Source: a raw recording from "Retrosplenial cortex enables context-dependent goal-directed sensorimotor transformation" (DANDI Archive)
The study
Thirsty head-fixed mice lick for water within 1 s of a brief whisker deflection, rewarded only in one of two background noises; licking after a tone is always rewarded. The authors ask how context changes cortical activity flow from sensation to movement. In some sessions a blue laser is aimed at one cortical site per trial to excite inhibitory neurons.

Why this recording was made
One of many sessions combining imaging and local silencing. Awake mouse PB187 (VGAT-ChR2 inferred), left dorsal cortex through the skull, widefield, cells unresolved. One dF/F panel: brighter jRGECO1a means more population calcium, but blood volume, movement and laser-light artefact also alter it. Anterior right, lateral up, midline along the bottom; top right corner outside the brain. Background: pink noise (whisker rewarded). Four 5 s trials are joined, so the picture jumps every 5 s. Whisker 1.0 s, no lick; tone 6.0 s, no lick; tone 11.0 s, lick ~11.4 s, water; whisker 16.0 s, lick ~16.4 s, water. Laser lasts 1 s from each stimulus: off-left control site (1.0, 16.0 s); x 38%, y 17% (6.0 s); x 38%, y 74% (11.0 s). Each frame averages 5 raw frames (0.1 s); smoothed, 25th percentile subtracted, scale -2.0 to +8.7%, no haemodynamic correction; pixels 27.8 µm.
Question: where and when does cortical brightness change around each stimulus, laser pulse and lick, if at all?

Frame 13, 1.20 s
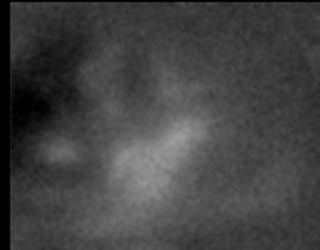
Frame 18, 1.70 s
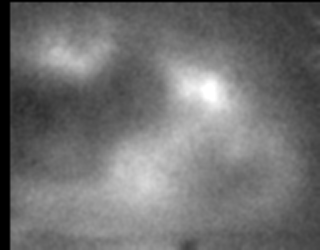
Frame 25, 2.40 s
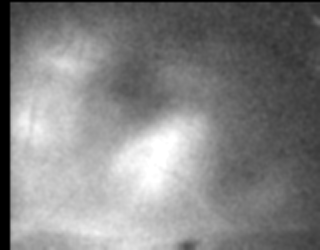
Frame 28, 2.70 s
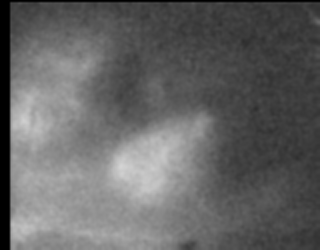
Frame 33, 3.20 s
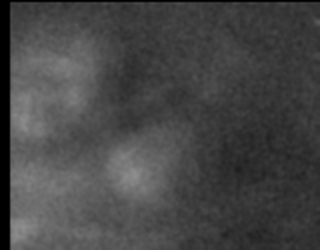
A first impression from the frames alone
A compact posterior focus brightens about 0.1 s after both whisker and tone onsets, perhaps a response to the laser flash. Seen: a small sharp spot at nearly the same posterior place is bright at 1.1-1.2 s (whisker), 6.1-6.2 s (tone, strengthening a patch present since 5.8 s) and 16.1-16.4 s (whisker). At 11.1 s that place lies inside the laser-linked dark zone. At 1.1 s it is already visible while medial-central cortex is still weak. The notes mention the spot but never assign it. Inference: a focus shared by two modalities need not be whisker or auditory. Every stimulus in this movie came with a blue pulse, so the spot could be visual or parietal cortex answering light that reached the eye; early arousal or movement modulation is the rival. Against a strict lock: a similar faint posterior glow occurs at 9.0 s without any event.

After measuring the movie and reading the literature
Small posterior brain spot brightens after some stimuli
In one recording a patch under a millimetre wide near the visual cortex brightened 0.1-0.2 s after two whisker flicks and one of two tones, but it repeated only weakly elsewhere, and whether the mouse's view of the laser, the stimulus itself or movement caused it was not tested.

The tests that could settle the cause are missing: laser-only trials and session averages from this mouse, retinotopy and video of movement. What follows separates what is seen from what is guessed.

Seen: in the main movie a patch of posterior cortex under a millimetre wide brightens in 3 of 4 stimulus trials (2 of 2 whisker, 1 of 2 tone), mainly in the 0.1-0.2 s frame. The fourth trial is clipped black at the site. Contrast was 1.09, 0.83 and 0.99, against a maximum of 0.43 at 120 non-event positions. The core rose more than all four flanks in these three trials, though barely at 16 s, and this was the only site in the field to pass 0.8 in all three. Frame averaging, baseline subtraction and trial joins do not create such a focus, but they limit timing, and the site was chosen from the same few trials. Medial-central cortex rises in the same frame, so the spot is not shown to lead it; the tone spot is 0.3-0.4 mm from the whisker spot.

Repetition is weak. Across five calcium movies 8 of 16 stimulus trials have a nearby peak: whisker 6 of 9, tone 2 of 7. Outside the main movie, 3 of 5 such peaks have a core above their flanks, only one of them clearly: a tone without laser. Its peak (0.70) is matched by 3.3% of non-event frames. One repeat is an edge, with no core rise at all. The tdTomato mouse shows nothing here.

The flash idea is permitted by place and latency: 473 nm light reached opsin-free visual cortex at about 122 ms. Against it, 0 of 2 laser-only trials and 0 of 1 tone with control laser in this mouse add a focus. Neither is decisive: the first comes from another mouse with the site darkened, the second had a prior patch.

My preferred guess, at about 45%, is a rapid stimulus-evoked posterior wave not tied to one sense. The nearest paper is the source, which reports spread from auditory cortex to retrosplenial cortex 'and nearby regions'. Sound-evoked visual-cortex activity can follow small movements. Against a movement version, the only available proxy, flicker in the outside-brain corner, was barely raised (1.01-1.31 times median). The visual-area label is inferred from the laser grid.

All this concerns two mice and a handful of trials. What is left as new is a single-trial focus of unknown cause, of modest interest.

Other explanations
1. Visual response to the laser flash, about 18%. For: site near visual cortex; 473 nm light in opsin-free mice drove visual cortex at about 122 ms, fitting the 0.1-0.2 s frame; no masking light in the Methods passages read. Against: 0 of 2 laser-only trials (-0.02, -0.01 at this site; -0.01, -0.10 at PB185's own focus site); 0 of 1 tone with the control laser in PB187 (-0.01); a focus after 1 no-laser tone. These tests are weak: the laser-only trials are another mouse with the site darkened by about 2%, and the tone-plus-control trial had a patch there beforehand.

2. Edge of laser darkening or of a wider patch, about 20% for the main movie, and likely in other movies. For: in 64 at 6.0 s the 'focus' has a core change of 0.00 between a flank at -2.32 and one at +0.86; in 12 at 6.0 s the lateral flank (3.42) exceeds the core (2.89). Against: in the main movie the core rises 1.8-2.9% and exceeds all four flanks in 3 of 3 trials; laser-only trials have dark flanks without a focus.

3. Spontaneous patch coinciding with stimuli, about 12%. For: 9.0 s, the pre-tone patch, and foci between events in 64, 51 and 14. Against: 3 of 3 above all 120 non-event positions.

4. Blood, motion or light artefact, about 5%. Against: fast, focal, no vessel shape, absent in one tdTomato mouse.

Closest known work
NEAREST OPENED: PMC13313688, the source itself: tone spreads to RSC and nearby regions, whisker to RSC; no separate posterior focus in the passages read. Left as new: only a single-trial, unregistered compact focus of unknown cause.
PMC9905016 (opened): sounds activate mouse V1, predicted by small evoked movements. Same: non-visual stimulus, visual cortex. Differs: electrophysiology, no task, no laser.
PMC11543908 (opened): 473 nm fibre light in opsin-free mice drives contralateral visual cortex, about 122 ms, abolished by 20 lux light. Nearest to the first reader's idea. Differs: fibre within cortex, darkness, no imaging.
PMC4686123 (opened): red light through a brain fibre activates retina and alters behaviour; 473 nm up to 10 mW gave no behavioural artefact.
PMC8285666 (opened): related whisker task; spread includes PPC. Differs: delayed licking.
PMC7142160 (opened): tone then texture engages RL, while PM and retrosplenial are suppressed.
PMC12436497 (abstract only): whisker map in visual area RL.

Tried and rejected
Pixel noise: rejected in time (0 of 120 positions) and space (one site only). Pure edge effect in the main movie: disfavoured by flank test; not rejected for other movies, where it weakens the repeats. Strict laser lock: 0 of 2 laser-only trials, weak test. Earlier onset than medial-central cortex: not resolved at 0.1 s. Strict stimulus lock: rejected, 8 of 16 trials. Fixed place: rejected; PB185 peaks lie about 5, 12 and 22 px away in 12 and 26-29 px in 14. My earlier figure of 8-15 px for movie 12 was wrong.

Processing: 25th-percentile subtraction is constant per pixel and cancels in post minus pre. Trial joins fall 1 s before each stimulus and were excluded from nulls. Averaging 5 raw frames blurs latency to 0.1 s but cannot make a focus. Light smoothing (0.8 px) is far smaller than the spot. Clipping at -2% affects 11.0 s, not the three positive trials at the site. Choosing four trials out of a session, and choosing the site from these same trials, can exaggerate regularity.

